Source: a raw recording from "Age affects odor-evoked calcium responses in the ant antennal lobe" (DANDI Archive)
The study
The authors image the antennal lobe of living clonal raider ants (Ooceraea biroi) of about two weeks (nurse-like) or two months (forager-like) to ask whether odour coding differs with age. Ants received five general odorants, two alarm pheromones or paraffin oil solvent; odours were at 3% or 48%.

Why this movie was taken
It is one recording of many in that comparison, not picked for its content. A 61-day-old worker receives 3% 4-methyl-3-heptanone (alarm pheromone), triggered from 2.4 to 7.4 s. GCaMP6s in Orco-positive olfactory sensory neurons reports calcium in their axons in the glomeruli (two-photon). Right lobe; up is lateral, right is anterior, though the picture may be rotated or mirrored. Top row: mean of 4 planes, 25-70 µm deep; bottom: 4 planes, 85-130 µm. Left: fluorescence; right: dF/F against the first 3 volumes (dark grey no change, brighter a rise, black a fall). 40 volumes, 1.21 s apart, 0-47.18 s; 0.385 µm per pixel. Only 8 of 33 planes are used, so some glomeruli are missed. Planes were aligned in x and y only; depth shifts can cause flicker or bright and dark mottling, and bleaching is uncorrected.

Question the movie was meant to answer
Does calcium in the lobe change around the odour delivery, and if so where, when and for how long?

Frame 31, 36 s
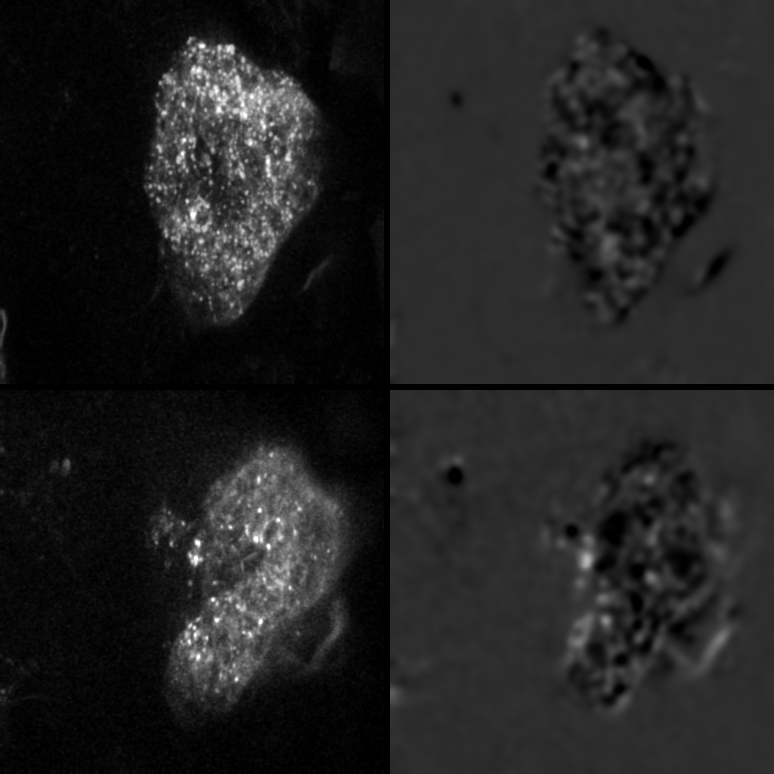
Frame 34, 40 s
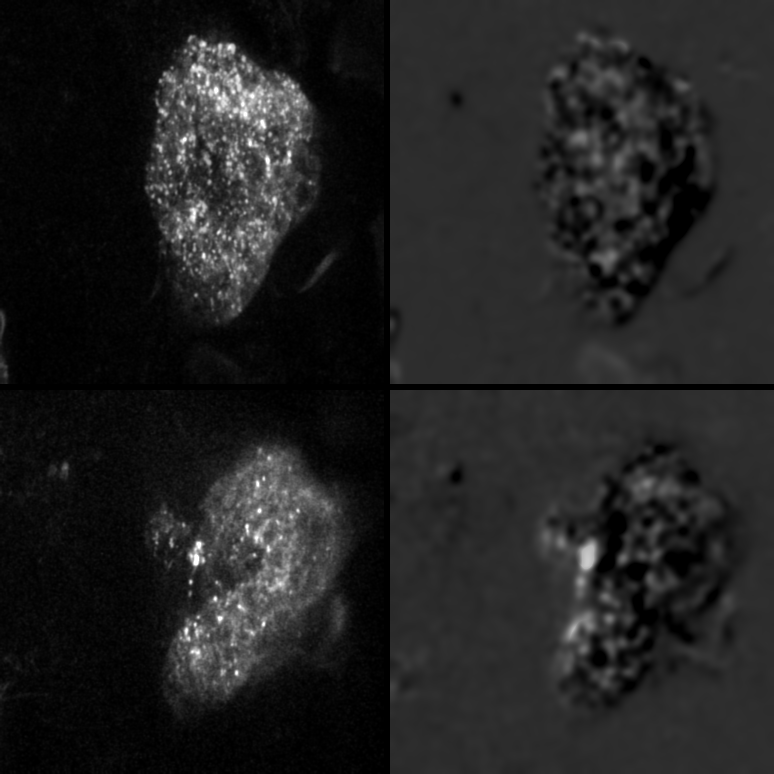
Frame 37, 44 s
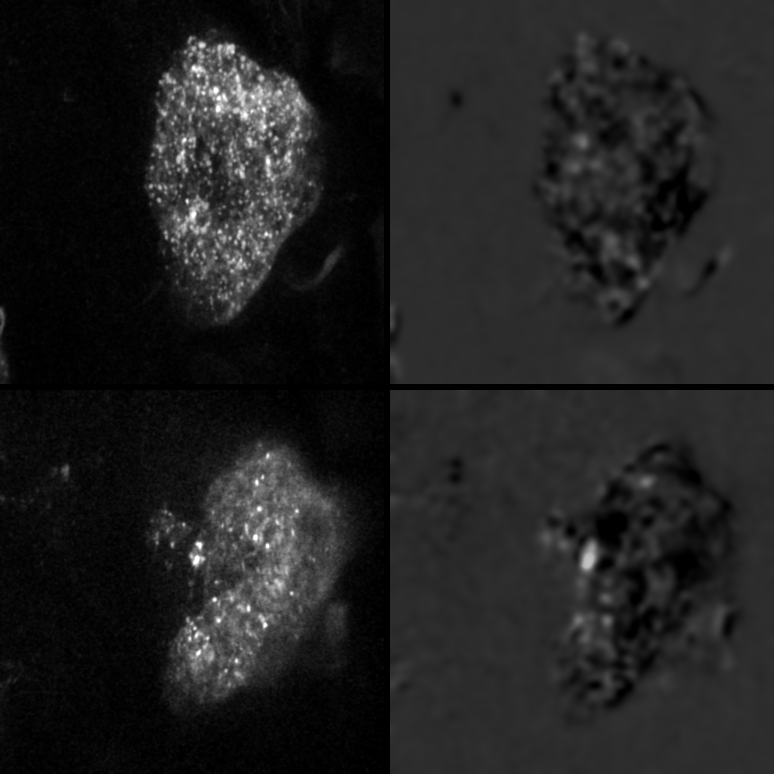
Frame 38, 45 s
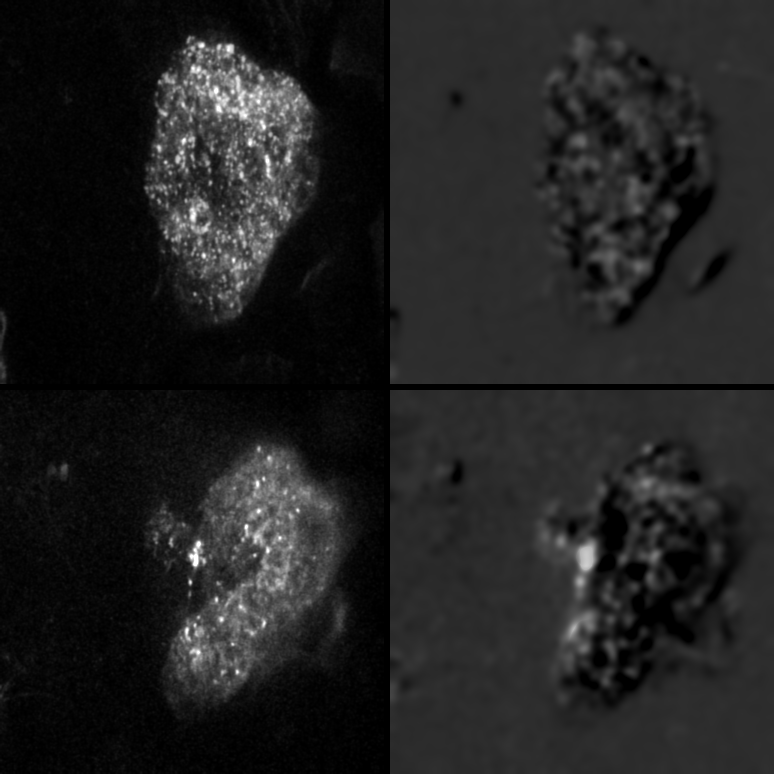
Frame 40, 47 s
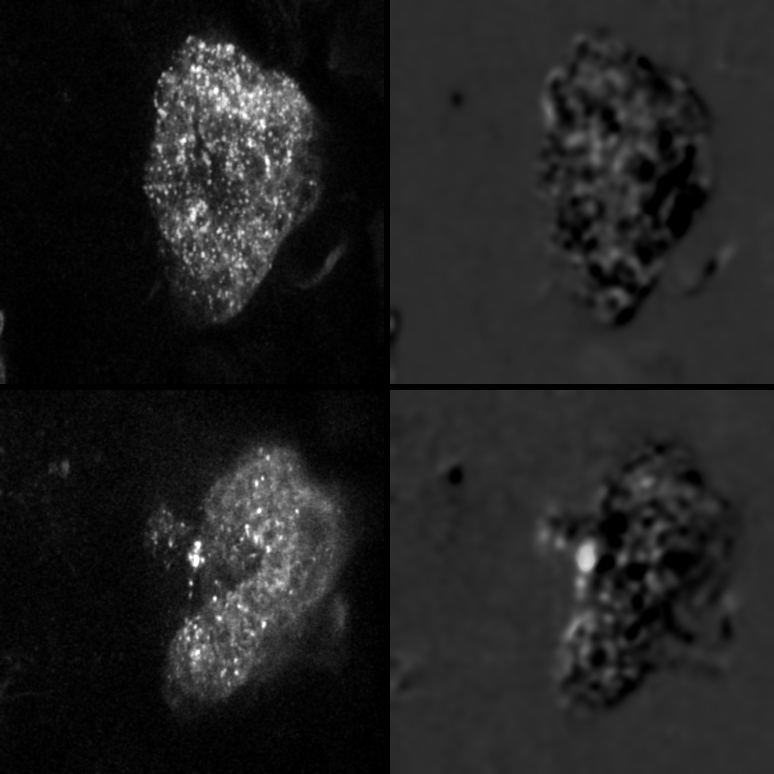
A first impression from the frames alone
Large calcium rise in one small axon site about 29 s after the odour trigger ended, still rising at the end of the movie. Seen: after about 10 s near rest, the spot jumps by about 30% within one volume (36 s), reaches about 70% by 40 s, holds about half above rest at 41-44 s and ends near 80%. It is the strongest lasting rise in the recording. It stays bright in every volume while the strip beside the lobe and the mottling change repeatedly, and raw fluorescence of the same puncta rises without them clearly moving. Established: Orco neurons in insects can fire without odour, and GCaMP6s reports calcium after spikes. Inference: spontaneous or state-dependent firing of one receptor type in an adult ant, or very delayed release of adsorbed pheromone. A rise that does not recover within the movie could also be calcium loading in a stressed axon. Slow drift that centres bright puncta in these planes is the main artefact rival.

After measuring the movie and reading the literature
One ant smell-axon site brightens twice, once late
In one recording of one ant given an alarm scent, a small cluster of smell-sensing nerve endings brightened around the puff, faded almost to rest, then abruptly brightened more about 29 seconds after the puff and stayed bright to the end; why is untested.

The cause of this event cannot be tested here: the full 33-plane stack, a red calcium-insensitive channel and odour-free trials are not available. What can be tested is whether the brightening is real, and it very probably is.

A compact group of bright olfactory axon puncta at the hind margin of the deep lobe stays within 15% of its starting value from 26.6 to 35.1 s, steps to 1.40 at 36.3 s, reaches 1.80 at 39.9 s and ends at 1.96, an underestimate because the display clips. The first reader missed that the same site had already risen from 6.0 s, inside the odour window, peaking at 1.55 at 14.5 s. The late event is a second, larger rise.

The pictures are means of four planes 15 um apart, taken from 33, so a depth shift could imitate a rise. When quiet and late volumes are paired by the texture around the site, the site still differs 1.54-fold; the highest of 1,085 overlapping control positions in five movies is 1.17, and a known edge artefact falls to 1.09. Fine beads on a strand below the cluster brighten with it, as expected if both belong to the same axons, which is inferred. Not all results agree: texture changes share 46-47% of the site's variance and predict part of the late level, only 6 of 50 pairs match at the strictest level, and within the cluster one punctum is flat and one dims. A local tilt in depth remains possible, at about 0.15.

The count is small: one late event in one of six movies. It is absent in both other trials of the same ant, including one with the same pheromone; in the three movies of other ants the site was not identified. The site's starting level differs between the ant's trials, which fits activity that fluctuates by itself but also a different focal position. Late odour release or antennal contact is not excluded. Axon stress is less likely, because the site had risen and recovered shortly before.

In the text read, the paper does not mention it; its peak window, frames 9-14, would miss it, and its area measure, frames 6-40, would include it if this were a focal glomerulus. The nearest opened work reports spontaneous calcium transients in olfactory neurons of pupae of this ant; flies show prolonged axon responses after odour offset. What is left as new is one adult example, chiefly a caution that an axon site can brighten well outside the odour window.

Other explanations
1. Depth shift between sampled planes (about 0.15). For: mottling exists, texture components share 46-47% of site variance, one punctum dims, only 6 of 50 pairs are matched at the strictest level. Against: matched x1.54 versus null maximum 1.17, and the one clear edge artefact drops to 1.09 under the same test. A tilt or local deformation moving only this cluster and its strand is not excluded.
2. Late odour release, re-exposure or antennal contact (about 0.2). For: the site rose in the odour window first, with its peak in the paper's frames 9-14. Against: decay to near rest first; no rise with the same odour in rec_16034362. Untested.
3. Loading or failure of a stressed axon (about 0.1). For: no recovery before the movie ends. Against: the site had risen and recovered about 10 s or more before the step. Order of the ant's trials is unknown, so later recovery is untested.
4. x/y motion, saturation or display scaling (<0.03): offset at most 1 px; clipping only understates the rise.

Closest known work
Nearest: PMC13733831 (opened; only the abstract was available): spontaneous calcium transients in GCaMP6s olfactory neurons of clonal raider ant pupae, with longer events at mid-metamorphosis. Same species, neuron class and indicator; differs in being developmental. Left as new: only that one similar-looking event may occur in a 61-day adult's axons.
- PMC5960692 (opened by keyword): Drosophila receptor axons show off and prolonged responses that evolve at odour offset; here the rise comes 29 s later after a return near rest.
- PMC6581506 (opened by keyword): Drosophila axon-terminal calcium stays high during 2-min stimulation; odour is present there.
- PMC8270923 (opened by keyword): Xenopus axon terminals show scarcely any distinct events without stimulus; vertebrate contrast.
- PMC5102459 (not opened, abstract opening): Orco described as pacemaker of spontaneous activity in moth receptor neurons.
- PMC5988719 (not opened, abstract opening): OR-complex-dependent prior activity in larval Drosophila receptor neurons.

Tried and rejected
- Depth shift as sole cause: texture regression leaves most of the step unexplained but not all of it; matched-pair test with null rejects it as sole cause in the sampled planes.
- My earlier argument that the edge rise in rec_16034362 matched less well: dropped. Relative to that movie its pairs matched as usual (0.70-0.74 against 0.69). The wider-disc matched test separates it instead (1.09).
- Lobe-wide brightening: absent.
- A rig event at about 35 s: steps at volumes 30-31 also occur in rec_16047430 but weaken to 1.15-1.16 when matched; the step search finds nothing comparable then in the same ant's ethanol trial, rec_16038025 or rec_16038883. Not fully excluded.
- A reproducible late pheromone response: 0 of 1 repeat trial in this ant.
- Positive control: the step search finds a visible step at volume 17 in the young ant's ethylpyrazine response.
- The early rise as a pheromone response: uncertain; the ethanol trial rises too, the repeat pheromone trial does not.

